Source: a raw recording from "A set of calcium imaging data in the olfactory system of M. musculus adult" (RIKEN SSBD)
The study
Two-photon GCaMP imaging in living adult mice, from sensory neurons in the nose to olfactory bulb glomeruli and mitral/tufted cells. The collection was made to compare activity during nasal airflow (natural breathing, artificial sniffing or continuous flow) and during odors at several dilutions.

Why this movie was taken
It is one of several running-wheel recordings of mitral/tufted cells expressing GCaMP6f (Thy1 line; brighter when calcium rises). Dendrites in glomeruli are inferred, as is awake natural breathing; the archive title instead says artificial sniffing. No odor is listed and sniff times are unknown. Both panels show the same 386 x 24 µm strip, 0.66 µm per displayed pixel (enlarged 3x). Top: fluorescence in gray, lightly smoothed. Bottom: dF/F, blurred by 5 µm; black no change, red +30%, yellow +80%, white +150% or more, blue -25%, cyan -50%. The baseline is the mean of the whole movie, not a resting period, so blue means below average, not necessarily inhibition. Detector offset was not subtracted. Frames are 0.034 s apart, from 60.0 to 75.0 s of a 419 s recording. There is no motion or bleaching correction, so movement may mimic signal; the narrow strip hides the surroundings. The excerpt was not chosen for its content and may be uneventful.

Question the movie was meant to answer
Does mitral/tufted calcium change over time without a listed odor, at what pace, and is any change shared along the strip or local?

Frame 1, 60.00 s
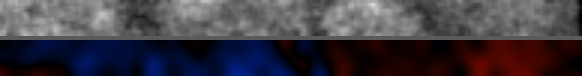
Mitral and tufted cells, the output neurons of the olfactory bulb, are carrying slightly uneven calcium along this strip. Each typically sends an apical dendrite into one glomerulus, where axons of sensory neurons expressing the same odorant receptor release glutamate onto its tuft, and periglomerular and short-axon cells shape that input. Spikes and synaptic depolarization let calcium into the dendrites. In cortical neurons GCaMP6f takes about 50 ms to rise and 150 ms to decay (PMC7378796), so it smooths fast firing without erasing a sniff-rate rhythm.

GCaMP fluorescence is grouped into four patches roughly 60 to 100 µm wide, the outer two cut by the ends of the strip. Dimmer gaps lie between them, which fits neighbouring glomeruli filled with labelled dendrites; the gaps are probably periglomerular borders or vessels.

Without an odor, airflow can still drive this circuit: other work shows that many sensory neurons respond to mechanical pressure, so breathing can pace the bulb. The recording asks whether such activity appears here, and whether glomeruli share it.

At this moment the two patches toward one end lie 3 to 5% below their movie average, the third 3% above and the last 7% above. Differences this small do not establish separate activity states, and one frame cannot show whether calcium is rising or falling.

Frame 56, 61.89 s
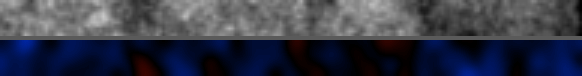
Mitral and tufted dendrites are pulsing about every 0.15 s, and each glomerulus adds slower changes of its own. The pulses are clearest in the third, which peaks at 60.24, 60.38, 60.51, 60.72, 60.86, 61.00 and 61.13 s, by 10 to 20% of its fluorescence; the first and fourth usually brighten with it, and the second often about one frame later. The second reaches its highest level, 27% above average, at 61.2 s, when the first is also at 21%, then falls below average by 61.48 s while the third stays about 13% above. The fourth holds up to 24% above between 60.7 and 61.2 s, then sinks. By now most of the strip is slightly below average.

Six to seven pulses a second fit awake sniffing, which spans 2 to 12 Hz in mice (PMC7378796), but steps on the wheel, at 3 to 8 Hz (PMC7046600), overlap that range. Sideways movement is a poor explanation because patch outlines stay in place; depth movement is not excluded. Each glomerulus probably has its own mix of airflow-sensitive input and local inhibition, which would give the slower differences.

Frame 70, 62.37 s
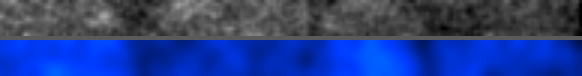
The pulses stop, and calcium drains from all four glomeruli together. Two last pulses come near 62.03 and 62.20 s. At the first the third glomerulus is about 20% above average and the first about 12%, while the second and fourth barely exceed theirs. After 62.20 s the usual next pulse does not come and fluorescence falls smoothly along the whole strip. By 62.37 s the first and third are about 25% below average, the fourth 20% and the second 18%; the dim gaps fall less.

A pause in airflow-driven excitation, as between sniffs, or inhibition spreading between glomeruli could explain a common fall, with unequal receptor input setting its size. The third loses about a third of its fluorescence in 0.17 s, a rate GCaMP6f can follow if calcium entry simply stops, since its decay takes roughly 0.15 s in cortical neurons (PMC7378796). A depth shift is therefore not required, though a shared fall alone cannot exclude one.

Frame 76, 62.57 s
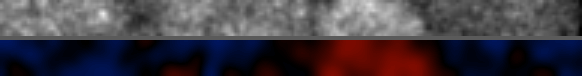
The mitral and tufted cells of the third glomerulus start a new pulse, and the other glomeruli follow. The shared fall slows and bottoms out near 62.47 s, with the third about 35% below average, the first a little less and the second and fourth 25 to 30%. The third then climbs to 9% above average within two frames and to 13% by 62.57 s, and the rise fills the patch up to its borders. The other three begin to climb more weakly at 62.51 s, make most of their rise about one frame later, and all reach just below average by 62.57 s.

A slowing decline followed by an abrupt rise is how GCaMP6f reports clearance and then renewed calcium entry, and unequal, staggered onsets within fixed outlines are hard to get from moving tissue. Calcium is the better explanation, though some movement may contribute.

The third also led the rise about half a second earlier. An inhalation reaching its sensory neurons sooner or more strongly would fit, but the strip shows no breath.

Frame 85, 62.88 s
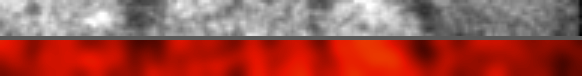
The glomeruli now brighten together, in the strongest shared rise so far, and they build it from successive pulses. The third's early pulse at 62.57 s did not carry the others straight up: it slipped to just below average by 62.64 s while they stayed below theirs. A second pulse at 62.71 to 62.75 s lifts the third to 20%, the first to 13% and the fourth to 9%, but hardly the second. All slip back by 62.81 s. The third pulse starts from this higher level, so by 62.88 s the third is about 32% above average, the first and second 25% and the fourth 20%. The dim borders rise less.

Synchronized receptor input during a series of sniffs could drive mitral and tufted cells this way, each pulse adding calcium before the last has cleared. The pulses are 0.14 to 0.17 s apart. The third loses most of its second pulse within about 0.1 s, quick but within reach of GCaMP6f decay, so it does not by itself require a depth shift. A decay lasting a few hundred milliseconds after this jump would further support real calcium entry.

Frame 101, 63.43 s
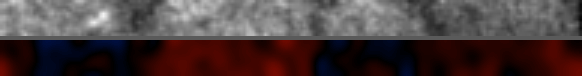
The shared burst passes from one glomerulus to its neighbours and then dies away, as calcium clears from their mitral and tufted dendrites. The third is already fading when the second and fourth reach their highest levels so far, about 40 to 50% above average near 63.0 s, while the first holds just over 30%. The third drops to about 10% by 63.16 s, the second fades mainly between 63.05 and 63.33 s, and the fourth stays near or above 30% until 63.26 s. Small pulses near 63.2 and 63.36 s interrupt the decline, so drive weakens rather than stopping at once. By 63.43 s all are within 10% of average.

This decay over a few hundred milliseconds meets the test I set, so calcium entry is again the better explanation. Patch borders stay within about 2 µm, and movement would not easily dim one whole glomerulus while brightening those on both sides.

Different receptor inputs responding at different phases of one breath would probably give this order; inhibition between glomeruli could also shorten the third's response.

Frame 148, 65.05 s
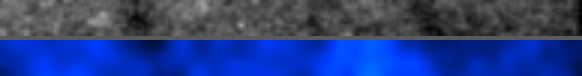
The mitral and tufted dendrites settle into weaker activity after the burst, with pulses continuing about every 0.17 s while the glomeruli share them unequally. The decline ends in a shared dip at 63.54 s, the third lowest at 25% below average; it then recovers first, in one pulse. The first stays low, more than 20% below at 63.74 s. The third pulses at 63.81, 63.98, 64.15 and 64.32 s. At 63.98 s it is 16% above, and the second peaks one frame later at 27% while the first and fourth are near average. At 64.50 s the second alone sits about 18% below, with the change ending at its dim borders. After a last pulse near 64.84 s all fall, and by 65.05 s the third is 28% below average, the first and second about 20% and the fourth 15%.

Dips confined to one glomerulus point to local differences in receptor input or periglomerular inhibition, since movement should disturb neighbours too. The final shared fall begins when the expected pulse fails to come, which fits a pause in excitation; broader inhibition or a depth shift remain possible.

A rhythm of about six pulses a second is clear in the third glomerulus, but what paces it is not.

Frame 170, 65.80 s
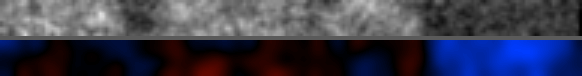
The mitral and tufted dendrites of the first three glomeruli recover from the shared low in repeated swings, while the fourth stays behind. The fall deepens until 65.18 s, with the third about 40% below average and the first and second about 30%. By 65.29 s the third is within 10% of average and the second nearly so, but the first barely responds. All dim again by 65.46 s. The first joins the next rise at 65.53 to 65.56 s, and after another dip near 65.70 s these three reach about average by 65.80 s. The fourth stays about 20 to 30% below until then, with the contrast ending at its border with the third.

The fourth's receptor neurons are probably weakly driven at this time, or local inhibition is holding its output cells down; tissue movement alone would not easily spare one glomerulus so sharply.

The peaks are now 0.24 to 0.27 s apart, slower than the 0.15 to 0.17 s pulses before the low, and each swing lets calcium fall further. Slower sniffing after a pause would fit, but so would slower steps. The third's large early rebound repeats what it did at 62.5 s.

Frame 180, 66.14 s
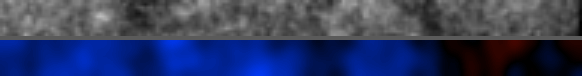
The glomeruli take part unequally in the next two swings, the second early and then not at all. Calcium in the second rises alone to about 10% above average at 65.84 to 65.87 s, one frame after the first and third have peaked and begun to fall. A shared fall then leaves the third and fourth 22 to 24% below at 65.97 s, the first 18% and the second 12%. By 66.04 s the third's mitral and tufted dendrites are back just above average, the first regains about 10%, and the fourth follows to 6% above at 66.08 s, but the second stays more than 10% below. By 66.14 s the third is falling again while the fourth remains near average.

The second's failure to respond ends at both its borders, so local receptor input or inhibition explains it better than movement, though depth shifts may deepen the shared fall. The fourth's low state was temporary, probably a pause in drive or passing inhibition.

The third leads the fourth again, and its latest peak comes 0.24 s after the previous one, keeping the slower pace seen since the low. Without sniff times its link to breathing remains unproven.

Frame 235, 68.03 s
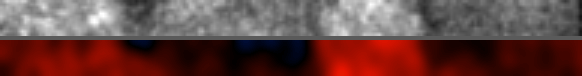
The mitral and tufted cells of the third glomerulus break from their neighbours twice, leaving a shared burst early and then escaping a shared low. Pulses return at 0.13 to 0.2 s, the first glomerulus climbs ahead from 66.5 s, and by 66.76 s the first, second and fourth are about 40% above average. The third peaks at only 16%, at 66.66 s, 0.1 s or more before the second and fourth, and is already fading; at 67.00 s it is 19% below while they are still above. All then drain smoothly from 67.35 s until 67.62 s, the third lowest at nearly 40% below, the first two about 30% and the fourth 22%. At 67.65 to 67.69 s the third alone jumps almost to average. It slips to 20% below by 67.83 s, and a second pulse then lifts it above average before the others join. At 68.03 s it leads at 23% above, with the first next.

Changes that stop at the third's borders, which stay in place, are strong evidence for local calcium changes rather than movement. The smooth fall without pulses looks like a pause in drive, ended by a pulse that reaches only the third. Its receptor neurons probably respond earliest or most strongly when airflow resumes, or it receives different inhibition.

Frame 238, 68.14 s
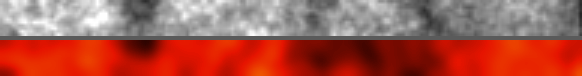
Calcium is passing from the third glomerulus to its neighbours: its mitral and tufted dendrites fade while those on both sides are still filling. The third falls from 23% above average to about 15% over 0.1 s, gradual enough for GCaMP6f clearing calcium. The second climbs from near average to 20% by 68.07 s and 30% by 68.14 s. The first, already raised, reaches a similar level, and the fourth makes most of its rise last, after 68.10 s.

The third also peaked before the second and fourth near 63.0 and 66.7 s, so in each strong burst so far it has faded while they were still filling. Opposite changes within nearly fixed borders again favour calcium over movement.

Receptor neurons feeding the third probably respond earlier in an airflow cycle, although inhibition recruited by the neighbours could also curtail its response. Without sniff times, neither can be confirmed.

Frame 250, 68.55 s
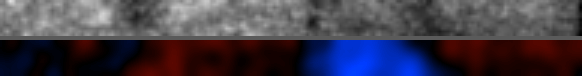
The glomeruli leave the shared burst in turn: calcium has already gone from the third, while mitral and tufted dendrites in the second and fourth stay filled. The third hovers within about 10% of its average from 68.20 to 68.41 s, whereas the second and fourth hold about 27 to 37% above theirs. Because GCaMP6f would fade over that time without new calcium, and small pulses near 68.27 and 68.41 s are visible, their cells are probably still firing. The first weakens to 20 to 27% from about 68.34 s.

After 68.44 s all four fall. By 68.55 s the third is 20% below average, the first about average, and the second and fourth only slightly above.

The contrast at the third's borders again points to locally timed receptor input or inhibition. The last step is different: every glomerulus loses roughly 15% of its fluorescence within 0.07 s. Drive ending together, with rapid calcium clearance, could do this, but so could a depth shift. As near 63 s, the third fades first.

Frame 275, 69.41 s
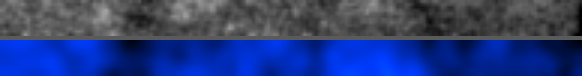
Excitation moves between the glomeruli while weak pulses continue about every 0.15 s. The third pulses at 68.62, 68.79, 68.96 and 69.10 s, reaching only 6 to 11% above average and falling back between. At the first pulse the mitral and tufted dendrites of the fourth brighten most, to about 20% at 68.65 s, and are near average by 68.82 s. The first rises on the next two, to 14% and then 22% at 68.99 s, with the second following late, at 13% by 69.13 s. At 69.27 s the third is still slightly above average when the first and second have dropped below.

The third's pulses come with or one frame before the others' responses, so the timing is steadier than the sizes: what changes from pulse to pulse is which glomerulus responds most. Airflow may recruit receptor neurons differently each time, or shifting inhibition may reshape a common drive.

After the weak pulse at 69.27 s the rhythm pauses and calcium drains smoothly. By 69.41 s the first and third are 20 to 23% below average, the second 18% and the fourth 12%. Shared loss of drive with calcium clearance fits this fall; a depth shift could add to it.

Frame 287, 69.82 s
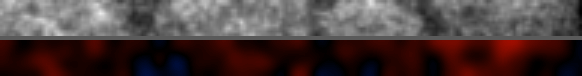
The glomeruli refill with calcium in two steps, and the third is again first out of a shared low. The fall deepens until 69.51 s, when the third is about 34% below average, the first and second 27% and the fourth 20%. By 69.54 s the third's mitral and tufted dendrites are already recovering while the others are still at their lowest. The third reaches average by 69.61 s with the first at 8% below; the second starts a frame later and the fourth hardly responds. All but the fourth slip back by 69.68 to 69.71 s. The next pulse, at 69.75 to 69.78 s, lifts the third and first above average and the fourth to 12%, and the second reaches average only at 69.82 s.

The second's delay ends at its borders on both sides, so staggered receptor input or local inhibition explains it better than movement, though the brief dip may include a depth shift.

The lows near 62.5, 65.2 and 67.6 s also ended with the third first, followed by a second pulse about 0.2 s later. Its receptor neurons may respond earliest when airflow resumes, but sniff times are missing.

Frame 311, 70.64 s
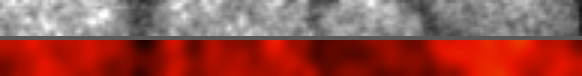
All four glomeruli are following pulses about every 0.14 s, and the second responds to some of them in swings of growing size. The third marks the pulses at 69.92, 70.06, 70.19, 70.33, 70.50 and 70.61 s, mostly 5 to 15% above average. Calcium in the second's mitral and tufted dendrites peaks about one frame later, at 13% near 70.09 s, 7% near 70.23 s and 22% near 70.37 s. The 70.50 s pulse reaches the third alone, at 13%, while the first, second and fourth stay near average; the next lifts the first and second to over 20% by 70.64 s. The fourth holds 16 to 22% until 70.26 s, is back near average by 70.43 s, then jumps to 29%.

A pulse confined to one glomerulus, and a regular delay in its neighbour, argue against depth movement as the sole cause. Out-of-phase receptor input or inhibition between glomeruli is likelier. The third is not working against the second; it leads it slightly, and the second skips one pulse. About seven pulses a second suits fast sniffing, although running steps could reach that rate too.

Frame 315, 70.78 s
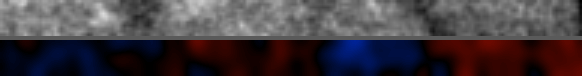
The mitral and tufted cells lose their excitation at staggered times as the shared rise ends. Calcium leaves the first and third glomeruli at once: the first slides from above 20% to about average by 70.74 s, and the third, which had joined only weakly, drops to 9% below by the same time. The second holds near 20% until 70.71 s, so its dendrites are probably still receiving drive, then falls almost to average by 70.78 s. The fourth, highest at the start, fades more slowly at first and remains 7% above.

These declines run smoothly over several frames with borders almost fixed, as expected for GCaMP6f reporting clearance. The third's loss of about a fifth in 0.1 s is quick but no faster than its other falls. Receptor input ending at different phases of airflow, or uneven inhibition, would explain the stagger. The third has stopped falling by 70.78 s, perhaps before another early recovery, but one frame cannot show that.

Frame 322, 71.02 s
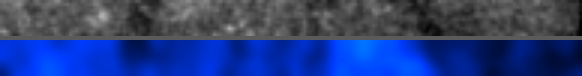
The third glomerulus does make the early recovery I left open, but it is brief and the others do not follow. Calcium in its mitral and tufted dendrites goes from 7% below average to 9% above in one frame, by 70.81 s, while the first and second stay near average and the fourth holds its modest level. A short volley from the third's receptor neurons would fit, since the jump stops at the border with the second.

After 70.85 s all four fall together and no further pulse comes. By 71.02 s the third is 28% below average, the first 23%, the second 18% and the fourth 10%. The smooth decline suggests drive has stopped and calcium is clearing, perhaps helped by shared inhibition, with the fourth still partly driven. The third loses about a third of its fluorescence in 0.17 s, the same rate as in its earlier pulse-free falls and possible for GCaMP6f clearance; a depth shift is not required but cannot be excluded. Its early rise therefore does not guarantee a shared burst.

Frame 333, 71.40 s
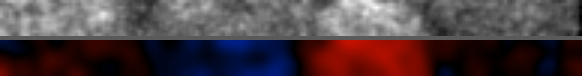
The glomeruli come out of the shared low in two steps, and the third again starts first. The fall deepens until about 71.09 s, when the third is about 36% below average, the first 30% and even the fourth 20%. By 71.16 s calcium in the third's mitral and tufted dendrites is clearly recovering, with the fourth rising alongside, and by 71.22 s both are within 10% of average. The second regains about half as much, but the first stays almost 30% down. The third then sinks back to 19% below by 71.29 s, until all four jump between 71.33 and 71.40 s: the third to 19% above average, the first and fourth just above and the second still slightly below.

The early step is weak in the second and absent in the first, so it is probably earlier receptor input or release from local inhibition. It strengthens the third's lead out of deep lows, seen also at 62.5, 65.2, 67.6 and 69.5 s, each time with a fallback before a second pulse about 0.2 s later. Two successive airflow cycles, the first exciting mainly the third, would fit, though a depth shift may add to the shared jump.

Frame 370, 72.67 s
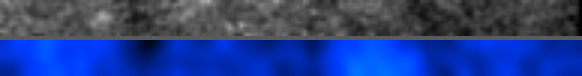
Excitation builds in the first glomerulus while the third keeps pulsing, before the whole row loses calcium. The third's mitral and tufted dendrites peak at 71.50, 71.67, 71.81, 71.98 and 72.12 s, about 0.15 s apart and 17 to 27% above average, falling back to between 2 and 7% between pulses. The first climbs to 23 to 25% by 71.55 to 71.65 s, with the second at about 15% near 71.57 s, then weakens. The strongest pulse, near 72.12 to 72.15 s, lifts the third to 27%, the first to 19% and the second to 9%, but hardly the fourth. Such unequal shares of one pulse favour local receptor input or inhibition over a single depth shift.

Drive then weakens unevenly: the fourth is 8 to 12% below average from 72.25 to 72.53 s, while the third still pulses slightly above and the second stays near average.

After a last small pulse at 72.46 s the rhythm pauses. By 72.67 s the third is 28% below average, the first 24%, and the second and fourth 17 to 19%. Shared loss of excitation would fit, and the third again swings most, perhaps because its airflow-driven input is strongest. It loses about a third of its fluorescence in 0.2 s, smoothly, as in its earlier falls; movement may add but is not needed.

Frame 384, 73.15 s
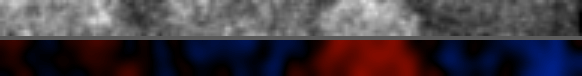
The glomeruli leave another deep shared low in two steps, and the third again goes first. The fall slows until about 72.80 to 72.84 s, as expected for GCaMP6f when drive stops and calcium clears: the third is about 40% below average, the first and second 32 to 34% and even the fourth 26%. By 72.91 s calcium has rushed into the third's mitral and tufted dendrites, bringing them within 6% of average, while the others recover only slightly. The jump fills the third up to both borders, so movement explains it poorly.

The third then falls back to 24% below by 73.04 s, before all four jump by 73.15 s, the third to 14% above average, the first slightly above, and the second and fourth just below.

The five earlier deep lows ended the same way, with two pulses 0.17 to 0.28 s apart. Two successive sniffs could produce it, the first exciting mainly the third because its receptor neurons are most airflow-sensitive, but inhibition lifting later elsewhere also fits. The final, shared jump could still include a depth shift.

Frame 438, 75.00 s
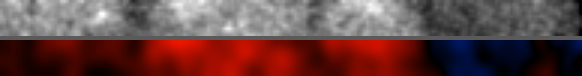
The mitral and tufted cells extend the shared jump into a train of pulses strongest in the third glomerulus, after which the second becomes the more active. The third peaks at 73.28, 73.46, 73.59 and 73.80 s, about 27 to 34% above average, with the first joining at up to 25%, the second at up to 26% near 73.66 s and the fourth weakly. The level stays up because new pulses arrive about every 0.17 s before calcium has cleared, which supports neural drive behind the earlier jump.

By 74.07 s all are low, the second most (16%) and the third least. The pulses continue, but the second now holds its calcium longer: it is 19 to 20% above average at 74.18 and 74.31 s, and at 74.38 s it alone is above average, by 16%, with the change ending at both its borders. That favours local receptor input or inhibition over movement. By 75.00 s the second and third are about 20% up, while the fourth stays slightly below.

So the third's larger swings are a tendency, not a rule, although it led out of every deep low. Without a listed odor, the output cells show a shared rhythm of about six pulses a second and glomerulus-specific responses to it; whether breathing sets that pace remains unproven.

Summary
Mitral and tufted cells collect sensory-neuron glutamate in glomeruli, where local interneurons shape their response. GCaMP6f reports calcium entering their dendrites but smooths fast firing. The strip probably crosses four glomeruli. They share a pulse about six times a second, clearest in the third, on top of slower bursts and pauses.

Weak pulses at 60 to 62 s gave way to a shared fall until 62.47 s; successive pulses then built a burst that all four shared by 62.88 s. It faded over a few hundred milliseconds, the third glomerulus first. Deep shared lows followed near 65.2, 67.6, 69.5, 71.1 and 72.8 s. In each, pulsing stopped and calcium drained smoothly, and in each the third recovered first, fell back, and rose again with the others about 0.2 s later. Bursts near 66.8 and 68.2 s were strong in the other three but weak or early in the third. The last train, from 73.1 s, was strongest in the third, with the second more active after 74.1 s. Airflow-driven input and inhibition probably shaped these changes; tissue movement may have added to them.

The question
Yes, fluorescence clearly changes without a listed odor, typically by 10 to 40% either way, and calcium is the best explanation for much of it. There are two paces. Pulses come about every 0.17 s (usually 0.13 to 0.21 s), and deep lows come every 1.6 to 2.7 s. Most of the change is shared: all four glomeruli rise at 62.88 s and fall at 72.8 s. Local differences ride on it: the third differs from its neighbours at 66.76, 67.69 and 68.14 s, and the second is alone above average at 74.38 s.

Sniffing in awake mice covers 2 to 12 Hz (PMC7378796), but running steps cover 3 to 8 Hz (PMC7046600), so breathing cannot be confirmed without sniff times. Sideways displacement is 1 µm or less and shows no such pulse, and the fine dendritic pattern is nearly the same at pulse peaks and troughs. That makes movement an unlikely main cause, though depth shifts are not excluded. Other work in awake mice attributes ongoing glomerular activity to airflow-evoked sensory spiking and also to cholinergic input from the brain (PMC13116878), so slow bursts need not come only from the nose.

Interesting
1. The third glomerulus recovered first from all six deep lows (62.5, 65.2, 67.6, 69.5, 71.1 and 72.8 s), with a second pulse 0.17 to 0.28 s later that the others joined more strongly. Two successive sniffs after a pause may recruit the third first and the rest next. I am confident of the pattern, less of the cause. Recording nasal pressure and receptor axon calcium, then blocking the nostril, would test it.

2. Neighbours can change in opposite directions, with the contrast ending at glomerular borders: at 68.03 to 68.14 s the third fades while the second and fourth fill. Inhibition between glomeruli or out-of-phase input could do this. I am fairly confident the differences are local, but unsure of the mechanism. Silencing periglomerular or short-axon cells while imaging receptor axons would separate these.

3. The second glomerulus follows the third's fast pulses by about one frame (roughly 35 ms), whereas the first and fourth show no clear lag. One tissue movement would not easily produce this delay; different sniff phases would. My confidence in the delay is good, in its cause moderate. Aligning the full recording to sniffs and wheel steps, with a calcium-insensitive reference fluorophore, would test it.

